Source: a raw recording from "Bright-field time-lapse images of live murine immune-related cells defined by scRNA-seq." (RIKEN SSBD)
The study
The depositors filmed single live mouse cells, then isolated each with an automated cell picker and profiled it by single-cell RNA sequencing, which gave its type. One set covers three cell lines (T cell, leukemia, hematopoietic progenitor); the other covers primary blood CD4+ T, CD8+ T and B cells.

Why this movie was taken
It is one recording of many in a collection pairing label-free movies with sequencing-defined cell types, and was not chosen for a particular event. The cell was typed as the leukemia line; the three lines were apparently imaged as a mixture (inferred from the file name). Greyscale bright field, Nikon Ti2-E, 20x, one focal plane; brightness is optical contrast and depends on focus, not a reporter. 30 frames, 1 min apart, 0 to 29 min. The field is 32 x 32 µm, enlarged 4x to 0.08 µm per pixel, with fixed contrast and no frames dropped or averaged. The crop appears re-centred on the cell in each frame (inferred), so travel cannot be read from position, and neighbours or debris may shift with it. Any other cell is of unknown type. No treatment, stimulus or control is recorded; medium, temperature and substrate are unknown.

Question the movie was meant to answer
What do the shape, outline and internal texture of this cell look like over 29 min, and do they change?

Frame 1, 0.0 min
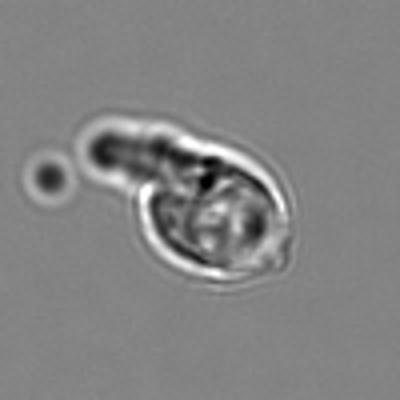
The leukemia cell is polarised rather than round. Its body is about 12 µm across, and a thick stalk about 5 µm long extends from one side. Opposite the stalk, the bright rim gives way to a thin, faint, ruffled margin, as expected of a flat lamellipodium. This is the "hand-mirror" shape of crawling leukocytes. In such cells, Arp2/3-driven actin assembly pushes the front outward, while RhoA and myosin II contract the rear into a uropod, with the nucleus usually in between. By that reading the stalk is probably the uropod, though one frame cannot show direction, and a cell extending a protrusion or starting to bleb could look similar.

Contrast here comes from refractive index and focus. The rounded, mottled region filling much of the body is probably the nucleus, with paler and darker patches that could be chromatin and nucleoli. The very dark spots at the stalk's base are dense granules, vesicles or lipid droplets, which often gather behind the nucleus. The sharp, continuous outline suggests an intact membrane. A separate sphere about 2 µm wide near the stalk's tip may be a shed fragment or debris.

With no stimulus recorded, the movie asks whether this polarity, outline and texture persist over 29 min.

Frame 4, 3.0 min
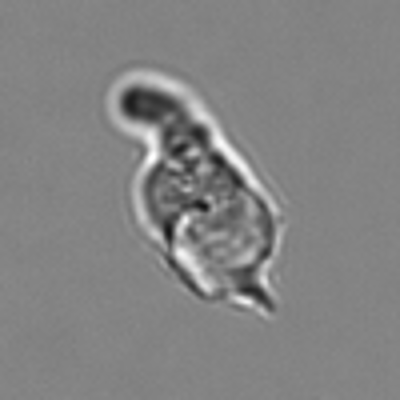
The leukemia cell is actively remodelling its front while keeping one polarity axis, which strengthens the reading of the stalk as a uropod. Within the first minute the ruffled margin spreads into a thin lamella several micrometres long. By 2 min it has shrunk to a short, spiky fringe, and by 3 min the cell has stretched to about 21 µm, with a tapered process and a sharp-edged fold at its front. Such extend-and-withdraw cycles probably reflect bursts of Arp2/3-driven actin assembly that collapse where adhesion is weak.

The stalk persists and bends as the body turns, unlike a bleb, which usually retracts within a minute or two. The small sphere falls behind on the stalk side and leaves the field, as expected if the cell crawls lamella-first, unless the sphere drifted.

Granules stay behind the body's centre and now also fill the stalk's widened base, perhaps squeezed rearward by myosin contraction. The smoother rounded region ahead of them is probably the nucleus.

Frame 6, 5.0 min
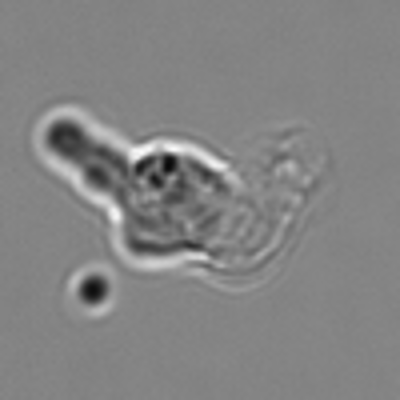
The leukemia cell is turning: it abandons its old leading process and builds a new front on one flank. At 4 min two protrusions coexist, a tapered process ahead and a small wedge-shaped sheet on the side. By 5 min the taper is gone and a broad, thin lamella reaches about 8 µm beyond the body on the wedge's side. In other leukocytes, competing Rac- and Arp2/3-driven protrusions share limited actin and membrane until one dominates, and that probably happened here. The body's bright rim fades toward the lamella, suggesting the cell is flattening against its substrate.

The stalk survives the turn and lengthens to about 8 µm, with a lump along it. The front may be stretching a still-attached uropod. Granules still cluster near its base.

A sphere appears beside the old process, then near the body's rear flank. Its return ahead of the cell, if it is the same one, weakens my earlier use of it as evidence of travel.

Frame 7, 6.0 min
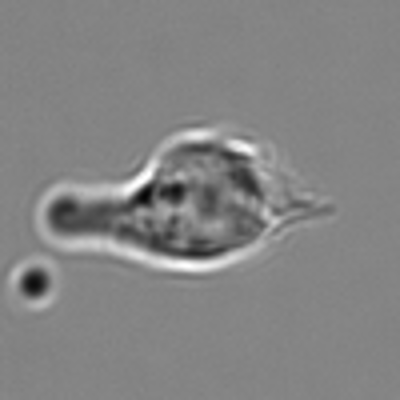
The leukemia cell has withdrawn most of its broad flank lamella within a minute, leaving a narrow, folded, pointed fringe about 5 µm long. A dark edge again bounds part of the body's front, but the bright rim returns only at the shoulders and has not closed across the fringe. This end has therefore probably thickened only in part, as the sheet collapsed or the body flowed forward into the space it held. The sphere now lies about 5 µm farther rearward relative to the cell, which fits an advance, but sphere drift could give the same result.

The turn seems complete: stalk, body and fringe now lie along one straight axis about 23 µm long. The stalk has lost its side lump and widens smoothly into the body, suggesting that the lump's contents were drawn into the shaft or body, perhaps as cortical tension evened out its outline. A dense granule sits wedged at the stalk's neck with others just ahead, so the rear organisation survives although the front is rebuilt each minute or so.

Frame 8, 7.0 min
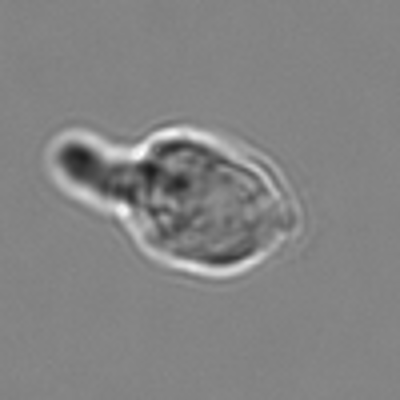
The leukemia cell has pulled in its pointed fringe and now carries only a low, smooth margin about 1–2 µm wide, curving close around the front of the body. The body has become a fuller oval and the whole cell has shortened from about 23 to 20 µm, so protrusion has probably paused while cortical tension, or forward flow of cytoplasm, fills out the front. My statement that the turn was complete was premature: stalk and body have swung together by roughly 25°, still nearly in line, through continued steering or passive pivoting on a weak attachment.

At the rear, the smooth taper has become a distinct neck with angular shoulders. Dense, textured material now extends into the stalk's base, and its rounded tip looks darker, from thickening or a focus change. A local actomyosin constriction could shape this neck, but myosin is not visible here. The sphere has left the field on the stalk side, which fits advance or drift equally.

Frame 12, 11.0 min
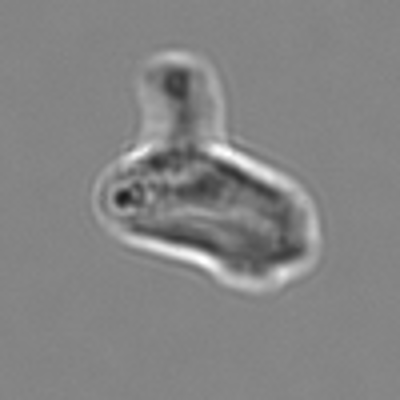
The leukemia cell loses its straight front-to-rear axis: its body lengthens to about 18 µm and the stalk now projects from its flank. The front keeps cycling, with a thin ruffled sheet at 8 min, little left at 9, a faint lamella at 10, then a blunt end with a low bulge at 11.

Between 8 and 9 min the whole cell swings by about 60°, then partly back by 10. This is probably pivoting on a weak attachment, which weakens my reading of earlier swings as steering. By 11 min the body and stalk have turned relative to each other, so bending or rolling must contribute.

The stalk, about 4 µm wide at 7 min, now looks 6–7 µm wide, with pale edges around a darker core. Cytoplasm may have entered it, but tilting out of focus would also broaden it. Dense granules have collected at the body's rounded end beside the stalk, so the granule-rich rear and the stalk no longer coincide. A second rear may be forming there, making the stalk's identity as the sole uropod less certain.

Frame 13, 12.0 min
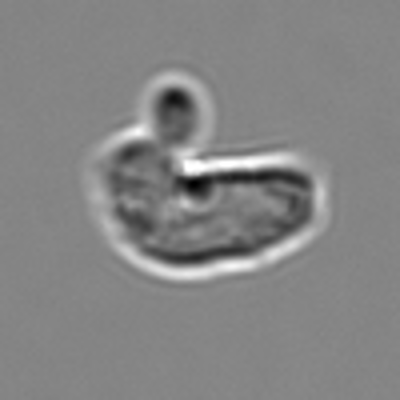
The leukemia cell bends into an elbow, and its stalk shortens from about 7.5 to 6 µm and rounds into a knob with a narrowed base. The stalk's pale flanks give way to a compact dark core about 3 µm wide, so cytoplasm has probably drained back into the body while cortical tension rounded the rest. Tilting toward the optical axis could also shorten it. The knob still abuts the body, so shedding is not shown.

The low bulge at the body's blunt end is gone, leaving a smooth convex flank opposite a straight, sharp one that meets the knob at a notch. Local actomyosin contraction could form this notch, as could rolling of a weakly attached cell.

The granules no longer cluster at the rounded end, which broadens and gains a faint, soft margin, perhaps flattening there. A dense spot now lies at the notch, possibly the relocated granules or a focusing effect of the fold. This weakens my suggestion that a second rear was forming at that end.

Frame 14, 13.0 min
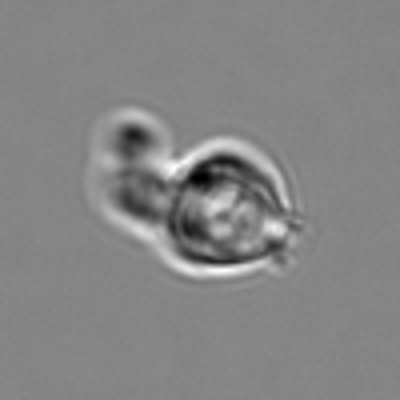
The leukemia cell regains a hand-mirror form: most of its volume gathers into a globe about 10 µm across, while the end that was broad and rounded narrows into a rear segment about 5 µm wide that still carries the knob. The straight flank bulges outward as the body shortens, so contraction at the rear probably drove cytoplasm, and perhaps the nucleus, forward. Rolling could contribute, but would not easily explain the new waist.

Short spikes and folds appear at the globe's far end, where there was a smooth margin a minute ago, so actin-driven protrusion has probably restarted opposite the stalk. The dense spot remains beside the notch, now just ahead of the waist, which favours real granules over a focusing effect.

A sharp dark arc crosses the waist, and mottling inside the globe is stronger; this may be the nuclear edge and chromatin, or a thicker body seen at a new focus. The rear is blurred, so its soft margin at 12 min may have been defocus rather than flattening.

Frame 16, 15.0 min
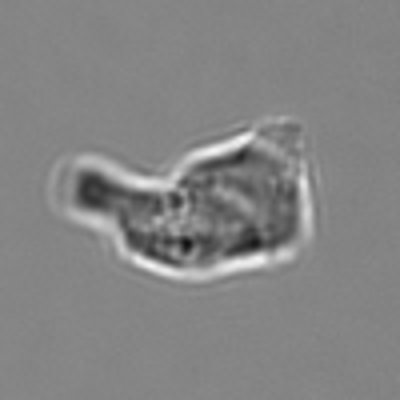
The leukemia cell straightens and re-polarises: its bent rear becomes a single stalk in line with the body, and a new front forms opposite. By 14 min the knob and rear segment have merged into one curved stalk, while the globe has stretched into an oval about 14 µm long and its spikes have disappeared. By 15 min the stalk is straighter, its base has widened into the body, and the front has become broad and angular. A thin, ruffled triangular sheet now projects from one front corner, so actin assembly has probably restarted locally. Front traction could have pulled out the bend, though rear contraction or pivoting could too.

Granules fill the rear half of the body beside the stalk, with smoother material ahead, restoring the alignment I thought lost at 11 min and again favouring the stalk as uropod. The mottling I attributed to chromatin at 13 min may instead have been granule-rich cytoplasm. A pale curved line between the two zones at 14 min could be the nuclear edge or a membrane fold; it is only a short streak by 15 min.

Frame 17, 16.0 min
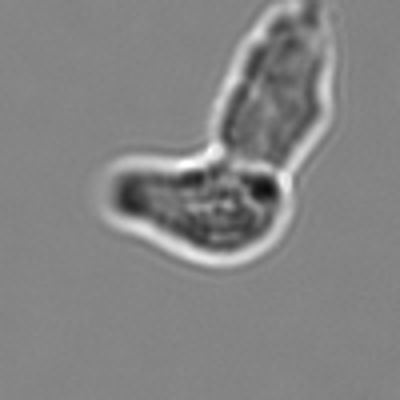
The leukemia cell has probably bent into an elbow, throwing its forward half out to one side. A smooth segment about 7 µm wide and at least 12 µm long now runs from where the triangular sheet stood, at roughly 70° to the stalked half, and leaves the field. Both parts together cover only about a quarter more area than the cell did a minute ago, close to its bent form at 12 min. The stalked part alone would be almost 30% smaller than the cell in any earlier frame. Granules lie in the stalked half with smoother material in the side segment, as expected of one polarised cell. Actin-driven extension and a sideways swing of a weakly attached front could together give this shape.

A second cell in contact cannot be excluded. Bright rims pinch at both corners of the junction, a pale line crosses most of it, and the view stays centred on the stalked half. However, part of the junction lacks a line, and a fold or cortical constriction at the bend could produce the rest. Adhesion or fusion is not shown.

The stalk is now a broad taper, so cytoplasm may have entered it. Beside the junction, a dark patch about 2 µm wide may be clustered granules or a focusing effect of the sharp bend.

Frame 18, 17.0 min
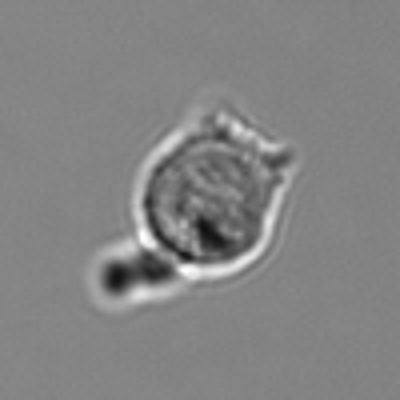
The leukemia cell gathers itself into a compact hand-mirror, with a globe about 10 µm across, a beaded stalk behind and a ruffled front opposite. The visible area falls by about a quarter. The simplest reading is that cortical tension pulled the bent forward segment back as the body rounded and thickened; departure of a neighbour would look similar. The line from stalk tip to front keeps nearly the direction that joined the two ends of the bent form a minute ago, and the stalk has turned only moderately. This favours recoil of one cell and makes a switch of the tracked cell unlikely, though not excluded.

The broad taper has narrowed to two dark lumps behind a sharp neck, so rear contraction probably drove cytoplasm into the globe. A pale line and dark arc cross the neck, from deep constriction or the body overlapping the stalk; severing is not shown. The folded front margin, about 6 µm wide, suggests renewed actin assembly. The dense patch now lies nearer the stalk, away from the bend, favouring clustered granules that moved or were carried by rolling over a focusing effect.

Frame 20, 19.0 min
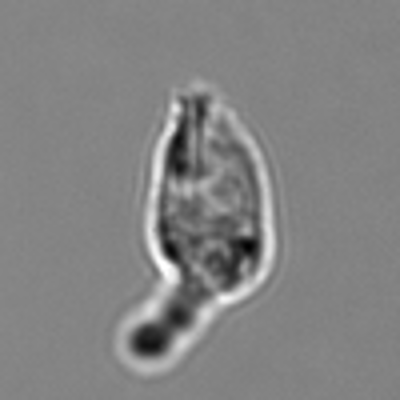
The leukemia cell stretches from its compact hand-mirror into a spindle, lengthening from about 19 to 23 µm. Its globe first becomes an oval and then a tapered body about 17 µm long, with the stalk still attached. The wide ruffle collapses to a small tuft by 18 min and is replaced by a blunt, narrow front. Straight folds now run about 5 µm back from that front, probably membrane buckled as protrusion narrowed or as actin bundles pulled lengthwise.

The neck reopens: the line across it is gone at 18 min, and by 19 min grey material runs continuously from body to stalk. This argues against severing at 17 min and suggests that rear constriction relaxed, or that the globe had only overlapped the stalk. The stalk smooths, then becomes beaded again while staying about 6–7 µm long, so cytoplasm may be redistributing along it.

Dense granules stay in the rear half, the largest cluster shifting to the flank away from the stalk and a smaller one remaining on the near flank. The whole axis swings by about 30° over the two minutes, so rolling or pivoting probably contributes.

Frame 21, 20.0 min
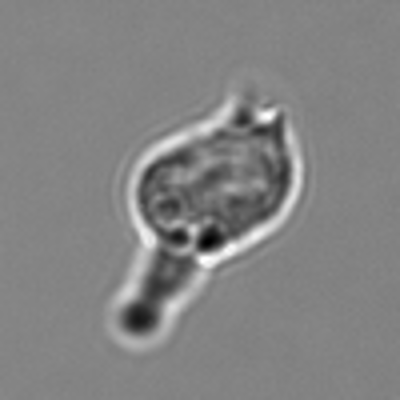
The leukemia cell gathers its spindle back into a broad body and lines it up with its stalk. The body shortens from about 17 to 14 µm and widens from roughly 10 to 12 µm, so cortical tension has probably rounded it as the narrow front withdrew. The long front folds vanish, favouring short-lived membrane buckling or actin bundles. Two small points with a faint veil between them remain, perhaps a collapsing lamella.

The stalk now measures about 7–8 µm, slightly longer than a minute ago; its inner bead is gone and its base is wider, leaving a single rounded tip. The bead's contents have probably spread along the shaft or entered the body.

Dense granules, on opposite rear flanks a minute ago, now form two clusters side by side at the stalk's mouth. Rearward flow, microtubule transport or rolling could bring them together. This shows that their flank position at 19 min was temporary. A pale arc below one cluster may be a membrane fold or a focusing effect, while grey material beyond it gives no sign of severing.

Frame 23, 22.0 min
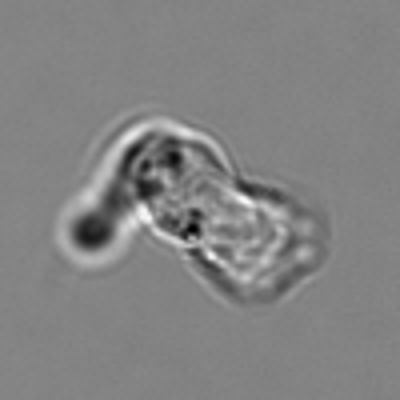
The leukemia cell rounds up, then flattens into a broad new front roughly at right angles to its old one. By 21 min the old front's points have largely gone and the body is a compact globe about 11 µm across, probably gathered by cortical tension. Within the next minute it stretches to about 18 µm, and its forward half loses its bright rim and gains a low margin 2–4 µm wide. The rear and stalk keep their bright rims, so real thinning against the substrate is more likely than a focus change alone. Arp2/3-driven actin assembly probably spreads this sheet.

The pale-edged, smoother region inside the sheet is probably the nucleus or thicker central cytoplasm flowing forward. An overlapping neighbour is less likely, as visible area rises only modestly.

The stalk becomes beaded, then ends in one round tip, bent sharply from the new axis. Dense granules spread from two clusters into several but remain in the thicker rear half, so front-to-rear sorting survives this turn.

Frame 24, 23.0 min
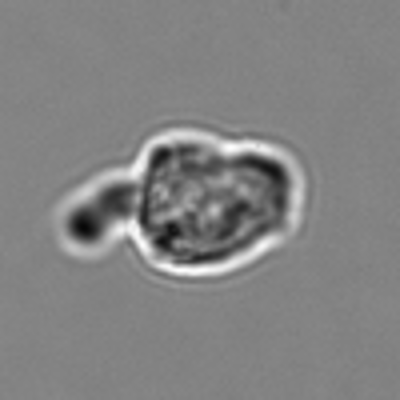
The leukemia cell has abandoned the broad front it built a minute ago and drawn itself into a thicker, compact body. Its low margin is gone, the body has shortened from about 18 to 12 µm, and a bright rim now surrounds the former sheet, which supports real thinning at 22 min followed by recoil. Weak adhesion probably let cortical tension pull the sheet in once actin assembly slowed. A shallow notch on one flank and a slight corner on the other may mark where the sheet joined the body.

The stalk swings from nearly a right angle to within about 30° of the body axis, through recoil or pivoting. A dark, straight edge again crosses its neck, from constriction or overlap; severing is not shown.

Dense granules remain clearest at one rear corner, but a dark patch also lies in the forward half, so sorting is less strict. The pale-edged region has dissolved into general mottling, making my nuclear reading at 22 min less likely than the border of thick cytoplasm.

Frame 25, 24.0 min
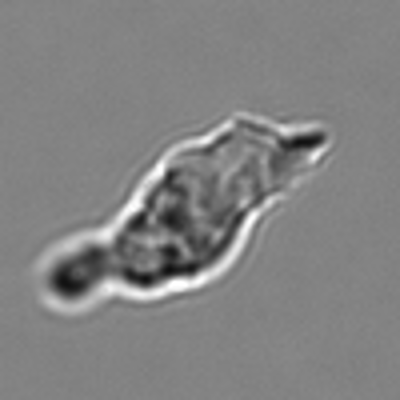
The leukemia cell re-extends along its stalk axis, stretching from about 19 to 25 µm within a minute as the body narrows from roughly 11 to 9 µm. Its blunt, bright-rimmed end becomes an angular, thin-looking front, so actin assembly has probably restarted soon after the recoil. A dense rod about 3 µm long edges this front, probably a folded ruffle or a bundled actin process. The stalk keeps nearly the same direction while the body swings about 30° into line with it, as if the new front pulled against a trailing rear; passive pivoting could look similar.

The dark edge across the neck is gone and grey material joins stalk to body, again favouring reversible constriction or overlap over severing. The stalk is slightly shorter and thicker, so some cytoplasm may have entered it.

Dense granules again fill the rear half, with smoother material ahead, so the looser sorting at 23 min was temporary and probably reflected compression of the cell.

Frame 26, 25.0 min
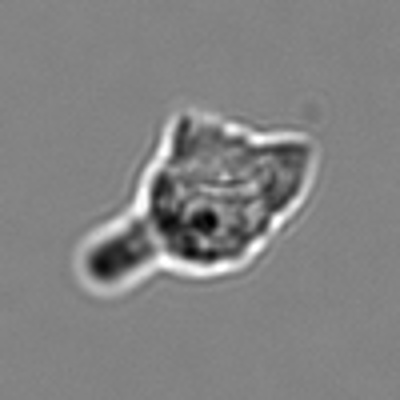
The leukemia cell draws its long front back and now carries two competing protrusions about 11 µm apart. The body shortens from about 20 to 15 µm and broadens from roughly 9 to 12 µm, so cortical tension has probably pulled it in once front growth stalled. The dense rod at the old tip has been replaced by a wedge-shaped lobe with a bright rim. On the other flank a new corner stands out, edged by a straight dark fold about 3 µm long, probably a ruffle or actin bundle. As at 4 min, the two may be sharing limited actin; neither yet dominates.

The stalk becomes a straighter, more even cylinder, and a pale line again marks its neck, from constriction or overlap.

Granules stay in the rear half, one dense spot about 2 µm wide now standing out, perhaps a cluster or one brought into focus. Pale and dark arcs separate them from smoother material ahead, marking either membrane folds or the nuclear edge.

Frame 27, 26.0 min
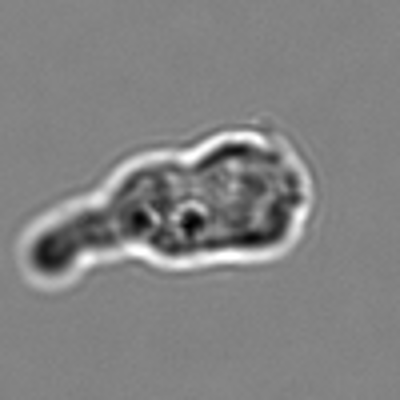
The leukemia cell resolves its two protrusions into one blunt front and stretches again along the stalk axis, from about 22 to 24 µm. The wedge-shaped lobe and opposite corner are gone. A single end with a low, folded margin now lies on the wedge's side, so that protrusion probably won, although the two could have merged. A dark band about 4 µm long along one shoulder may be the corner's fold carried round, or a new one. A shallow indentation behind this shoulder gives the body two lobes, perhaps from local cortical contraction or from the old corner recoiling.

The pale line at the neck has disappeared and grey material runs into the stalk, again a reversible change. The stalk bends slightly.

Two dense spots now stand out in the rear half about 4 µm apart, one close to the stalk's mouth, as if stretching spread the clusters. Their pale crescents could be vacuole edges or focus halos. The earlier arcs have vanished, favouring transient folds over the nuclear edge.

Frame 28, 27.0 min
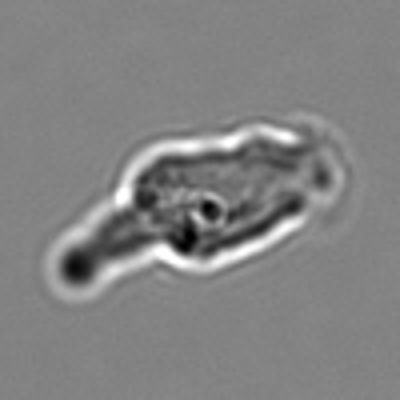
The leukemia cell pushes its single front out again, so the protrusion that won at 26 min is still growing. The bright rim now stops at both front shoulders, and a thin, faint, curved margin reaches about 3–4 µm beyond them, as expected of a flattening lamella probably driven by Arp2/3 actin assembly. The flanks stay sharply rimmed, so defocus of the whole cell does not explain it, although local tilt could contribute. A dense spot inside the sheet may be a ruffle or folded membrane.

The two-lobed outline has mostly smoothed out, favouring a short-lived cortical indentation. At the rear, the stalk straightens and keeps its length of about 8 µm, while the body forms squarer shoulders around its mouth. Grey material still runs into it, so the rear remains connected.

Granules remain in the rear half but rearrange: one dense spot with a pale ring lies mid-body, another sits against a rear flank and a fainter one at the opposite shoulder. Transport, cytoplasmic flow or rolling could each do this.

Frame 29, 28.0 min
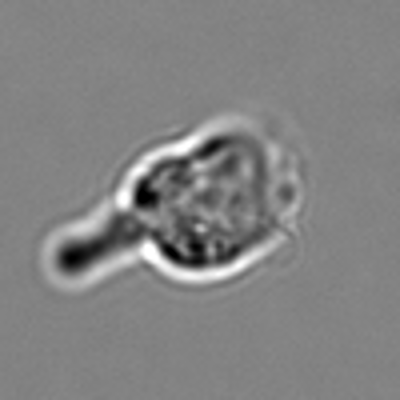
The leukemia cell pulls its extended body back into a broad, thick globe but keeps a thin front, so this recoil is only partial. The cell shortens from about 25 to 21 µm and the body widens from roughly 9 to 12 µm, as expected if cortical tension outpaces protrusion on weak adhesion. A smooth, dark curved edge now bounds the thick body. Beyond it, a faint, lumpy veil 2–3 µm wide spans the front, with a fine spike at one corner, probably a filopodium or membrane fold. A dense spot persists in the veil, about 3 µm nearer the stalk tip, so the sheet was probably drawn inward as a unit.

The stalk stays nearly as long and straight, but its dark core now fills more of the shaft, from cytoplasm entering or a focus change.

Granules line one rear flank and the opposite rear shoulder, while the ringed mid-body spot is gone, having moved or left focus. The forward half is now mottled, as in earlier compact phases, probably because thickening overlays more cytoplasm.

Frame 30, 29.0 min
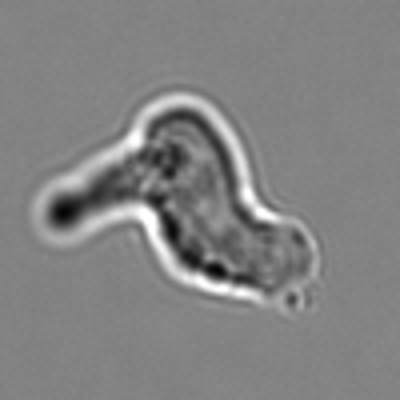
The leukemia cell turns again, pushing out a rounded front lobe about 5 µm wide near the corner that carried the fine spike. The body lengthens from about 12 to 17 µm, narrows to about 8 µm and bends roughly 80° from the stalk, which keeps its direction. The lobe is smoother and more finely rimmed than earlier ruffled fronts, so cytoplasmic pressure may have helped actin assembly inflate it. The notch behind it could be a cortical constriction. The veil is gone apart from small dense spots beside the lobe, probably its collapsed remnant.

The stalk's neck opens into a broad, granular funnel, again arguing against severing. Granules cluster at its mouth and line the inner flank well into the forward half, with smoother material, possibly the nucleus, along the outer curve. Front-to-rear sorting is therefore looser than I had suggested.

Over 29 min, the front, body shape and texture are repeatedly rebuilt, while a stalk-like rear and a largely sharp, apparently intact outline persist; only the 16 min frame may include a second cell. The visible area rises by roughly 15% from the first to the last ten minutes, so the cell may be spreading slightly, unless focus changed. Net migration remains unmeasured.

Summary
The leukemia cell behaves like a weakly attached, polarised leukocyte: an unstable front is rebuilt every minute or few while a stalk-like rear, probably a uropod, persists. In other leukocytes, Arp2/3-driven actin assembly extends the front and RhoA–myosin II contraction shapes the rear; neither is labelled here.

It starts as a hand-mirror (0 min), extends and withdraws thin fronts (1–6 min), and turns onto a flank lamella at 5 min. Its axis breaks down at 11–12 min, when the stalk projects from the flank and shortens to a knob, then recovers by 15 min. At 16 min it probably bends into an elbow with a long forward segment. Its total visible area is then close to the bent forms at 12 and 29 min, although a pale line at the junction leaves a touching neighbour possible. By 17 min it is compact again. It then alternates between stretched forms (19, 22, 24, 26–27 min) and compact ones (20–21, 23, 28 min), probably as protrusion and cortical tension trade dominance. At 29 min it bends sharply from its stalk behind a rounded front lobe.

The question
The movie answers partly. Shape clearly changes: a globe with a short stalk (17 min), a 25 µm extended form (24 min) and a bent body (29 min) all occur. The outline stays largely sharp and apparently intact, but its front edge switches between ruffles, thin sheets and smooth rims (0, 5, 17, 22, 27 min). Texture also changes: dense granules are usually rearward (15, 24 min), but gather away from the stalk at 11 min and line a flank at 29 min. Single-plane focus and rolling leave the causes of texture changes, and the nucleus, uncertain. Shape changes are mostly reversible, but visible area rises by about 15% from the first to the last ten minutes, from slight spreading or a focus change. The stalk's direction turns smoothly through 15–18 min, making a cell switch unlikely. Travel is unmeasurable.

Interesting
1. The stalk outlasts many fronts, and lines across its neck appear and vanish (17–19, 23–26 min). This could mean a stable uropod with reversible constriction. I am fairly confident that a stalk is present in most frames, but less so about constriction over overlap. Confocal stacks with membrane dye, myosin and uropod markers such as ezrin or CD44, plus ROCK inhibition, would test it; membrane dye would also separate a bent cell from a touching pair, as at 16 min.

2. Fronts often collapse within 1–2 min, with body rounding (22–23, 27–28 min), suggesting weak adhesion under cortical tension. The recoil is clear, its cause moderately likely. Compare adhesive and passivated substrates, inhibit Arp2/3 or myosin, and image faster with interference reflection.

3. Granules usually return to the stalk side after disruption (11–15, 23–24 min), which could reflect microtubule-based positioning, rearward flow or exclusion by the nucleus. In polarised T cells, endo-lysosomes gather at the uropod (PMC13503823) and most microtubules lie there behind the nucleus (PMC2808253). Confidence is low to moderate, given rolling. Label lysosomes, lipid droplets, nucleus and centrosome in 3D, and depolymerise microtubules, while controlling for the RhoA activation this causes (PMC2808253).

